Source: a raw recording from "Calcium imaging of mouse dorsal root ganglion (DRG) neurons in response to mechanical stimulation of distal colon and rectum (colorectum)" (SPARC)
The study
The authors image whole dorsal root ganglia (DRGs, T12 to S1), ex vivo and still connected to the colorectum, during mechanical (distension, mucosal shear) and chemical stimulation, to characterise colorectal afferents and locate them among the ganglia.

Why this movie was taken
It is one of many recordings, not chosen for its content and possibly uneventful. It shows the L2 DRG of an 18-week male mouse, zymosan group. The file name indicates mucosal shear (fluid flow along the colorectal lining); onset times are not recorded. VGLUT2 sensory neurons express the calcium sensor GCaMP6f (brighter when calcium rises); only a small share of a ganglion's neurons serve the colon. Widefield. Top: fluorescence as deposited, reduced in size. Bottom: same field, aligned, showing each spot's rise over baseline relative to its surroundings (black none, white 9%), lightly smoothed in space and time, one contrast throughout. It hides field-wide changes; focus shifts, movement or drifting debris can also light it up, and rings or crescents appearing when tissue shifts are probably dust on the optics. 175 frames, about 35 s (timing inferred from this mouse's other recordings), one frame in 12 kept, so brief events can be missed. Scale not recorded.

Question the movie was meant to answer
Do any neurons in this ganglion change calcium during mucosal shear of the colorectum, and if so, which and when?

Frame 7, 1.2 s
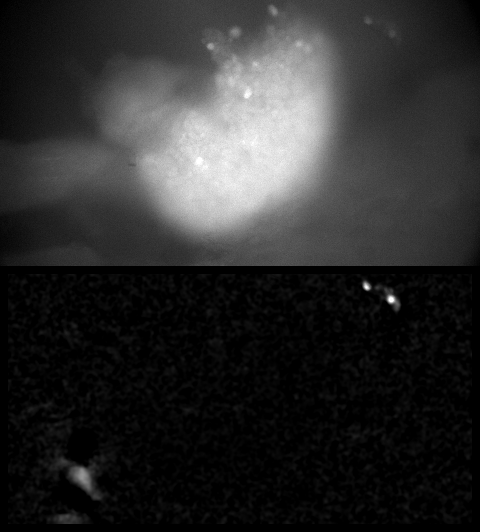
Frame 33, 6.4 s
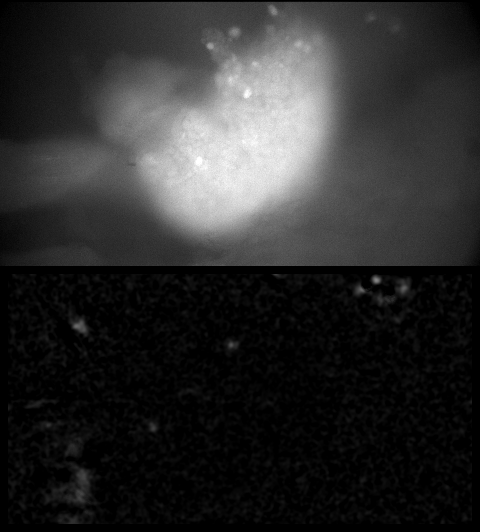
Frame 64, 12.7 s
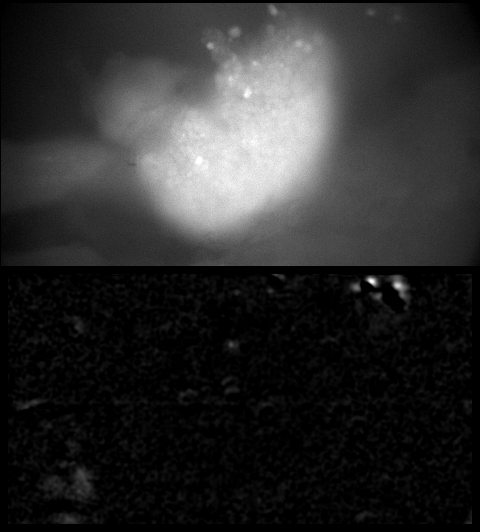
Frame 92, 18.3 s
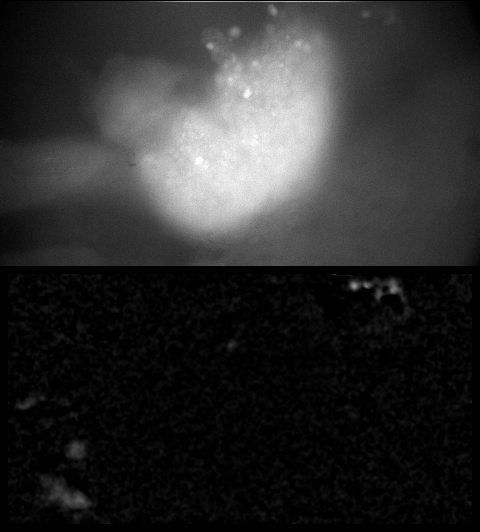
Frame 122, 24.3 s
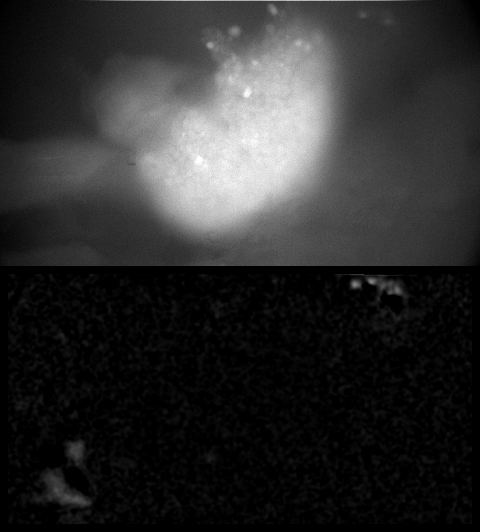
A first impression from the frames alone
One neuron holds a slow rise lasting over 20 s that begins before any strong tissue motion. Seen: a compact, fixed rise starts at about 2 s, climbs over about 4 s, stays near its plateau to about 15 s, then declines and is gone by about 25 s. It begins about 3 s before the strong motion, and its bright neighbours do not follow it. Known: GCaMP6f usually fades noticeably within seconds of a single burst, so calcium held this long needs repeated firing, slow clearance or store release. Inference: this may be spontaneous tonic activity. It could also be a slowly adapting stretch-sensitive ending that follows gradual filling of the colorectum before flow shifts the tissue; that would be a response to wall tension, not shear. A slow focus drift remains possible.

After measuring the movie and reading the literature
One gut-ganglion neuron brightens slowly before visible motion
In one recording of a mouse sensory ganglion still connected to the gut, one nerve cell slowly brightened by about 4% and faded over roughly 30 seconds, starting before any visible tissue movement; it did not do so in three other recordings of that ganglion, and its cause was not tested.

The untested part comes first: there was no spike block, pressure log or full-rate trace, so cause and mechanism are open. The claim covers one event in one cell of one mouse.

A compact soma near the concave margin of this L2 ganglion brightens slowly and fades. In the deposited fluorescence, registered and with a local ring subtracted, it gains about 4.1%, reaches half of that at 2.8 s, holds a plateau from about 6 to 15 s, and falls nearly linearly to its starting level at about 30 s. It is already rising in the first second, so its true baseline and onset are unknown. The first reader's limits, 2 s and 25 s, reflect clipping in the processed panel.

It precedes visible motion. Over the first 2.5 s, with shift under 0.25 pixel, it rises 0.59% per second, while the other 95 soma-like maxima average 0.003 (SD 0.081). In two still windows it changes by +1.04% and -1.13%, about 5.5 SD of those maxima. The spot keeps nearly the same width and place, and none of the 95 reaches a quarter of its projection. These results favour a cell changing brightness.

Two measurements go against a clean separation. Shifts and sharpness jointly fit 41% of the trace and three neighbour components fit 59%, both slightly above phase-random surrogates (p=0.04 and 0.02). Some shared drift may therefore contribute, and I lowered my confidence to about 60%.

The same cell shows no such event in 3 of 3 other recordings of this ganglion, where a synthetic copy of the event is recovered (coefficients 4.5-4.7, against -0.1 to -0.06 without it). Only one of these, graded distension, is at the same focus. There the ganglion moved 18 pixels and the cell stayed flat, which weakens the stretch-ending idea without excluding it. Across six movies, only the target was an isolated rise and fall lasting over 10 s unrelated to shift.

Frame selection or binning could hide individual spikes but should not create a localized slow rise. Repeated low-rate firing would suffice, since the source reports 1.31 s spike transients and a raised baseline above 0.5 Hz; slow non-spiking calcium is equally compatible.

The source paper reports only evoked responses. The nearest work is PMC11017743: spontaneous DRG activity in 10.2% of control and 31.5% of inflamed mice's neurons, mostly blocked by lidocaine after CFA. What is left is one unusually long, smooth event, a minor case of a known kind. A full-rate trace and a nerve or ganglion spike block would decide its nature.

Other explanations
1. Focus, z or tissue drift (about 15%). For: above-chance shared variance (41%, 59%); neighbour depth unknown; slow spots following shift are common in other movies. Against: still-window changes, constant width, simple sharpness correlation only 0.13, no relation to pulsatile shift (r=-0.15), residual range 2.6%.
2. Slow stretch-sensitive ending following gradual filling (about 8%). For: creep from about 3 s. Against: rising earlier; declining through 15-28 s while pulsing continues; flat during distension displacing the ganglion 18 px at the same focus, 1 of 1 same-focus movie. Pressure unlogged.
3. Recording-start or excitation-light effect (about 8%). For: rise from frame 1, first frame slightly brighter. Against: 0 of 3 other recordings.
4. After-effect of an earlier stimulus (about 6%). Recording order unknown; it rises, not decays, at the start.
5. Bleaching or processing (about 3%). The ring falls about 0.8% by the end and dips up to 2% in motion; the signal is in the deposited panel.

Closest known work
Nearest: PMC11017743 (opened): spontaneous DRG transients in vivo, 10.2% of neurons in control and 31.5% in CFA mice, 91.9% blocked by nerve lidocaine in CFA mice. Same: unstimulated single-neuron DRG calcium activity. Differs: L4, GCaMP6s, in vivo, 5-min recordings, spike block tested.
PMC6625980 (opened): spontaneous transients lasting 5.8 s in 14.1% of neurons in awake mice; prolonged elevation after formalin. Differs: shorter when unstimulated, GCaMP6s.
PMC5898788 (opened): about 5% fluctuate spontaneously; spike decay about 0.7 s.
PMC6513768 (opened): same laboratory and similar preparation; evoked responses; return to baseline in 1-2 s.
PMC7991386 (opened): source.
Left as new: only one ~30 s smooth event in a colon-attached L2 ganglion, untested for cause.

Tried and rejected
- First slow-event scan regressed out shift and missed the target itself, so it failed its positive control and is discarded; the second scan finds the target.
- Detection-rule claim (3% in 200 ms; band-pass): tested, not discriminating, dropped.
- 'No neighbour shares the signal' narrowed: 0 of 95 exceed 25% of its projection, but three neighbour components jointly fit 59% (surrogate p=0.02).
- 'Sharpness does not track it' narrowed: simple r=0.13, but shifts plus sharpness jointly fit 41% (p=0.04).
- Negative neighbour at (210,46), projection -0.49, is a bright edge soma that dims during motion.
- Repetition in other mice, a zymosan effect and identity as a colon afferent: not claimed (one cell, one mouse; it never responded to a colon stimulus in the 3 other movies).
- Data reduction: binning and 1-in-12 frame selection could hide spikes and make a spike train look smooth, but not make a localized 28 s rise; the processed panel altered only apparent onset and end. Intensity is reduced-size 8-bit, so amplitudes are approximate.

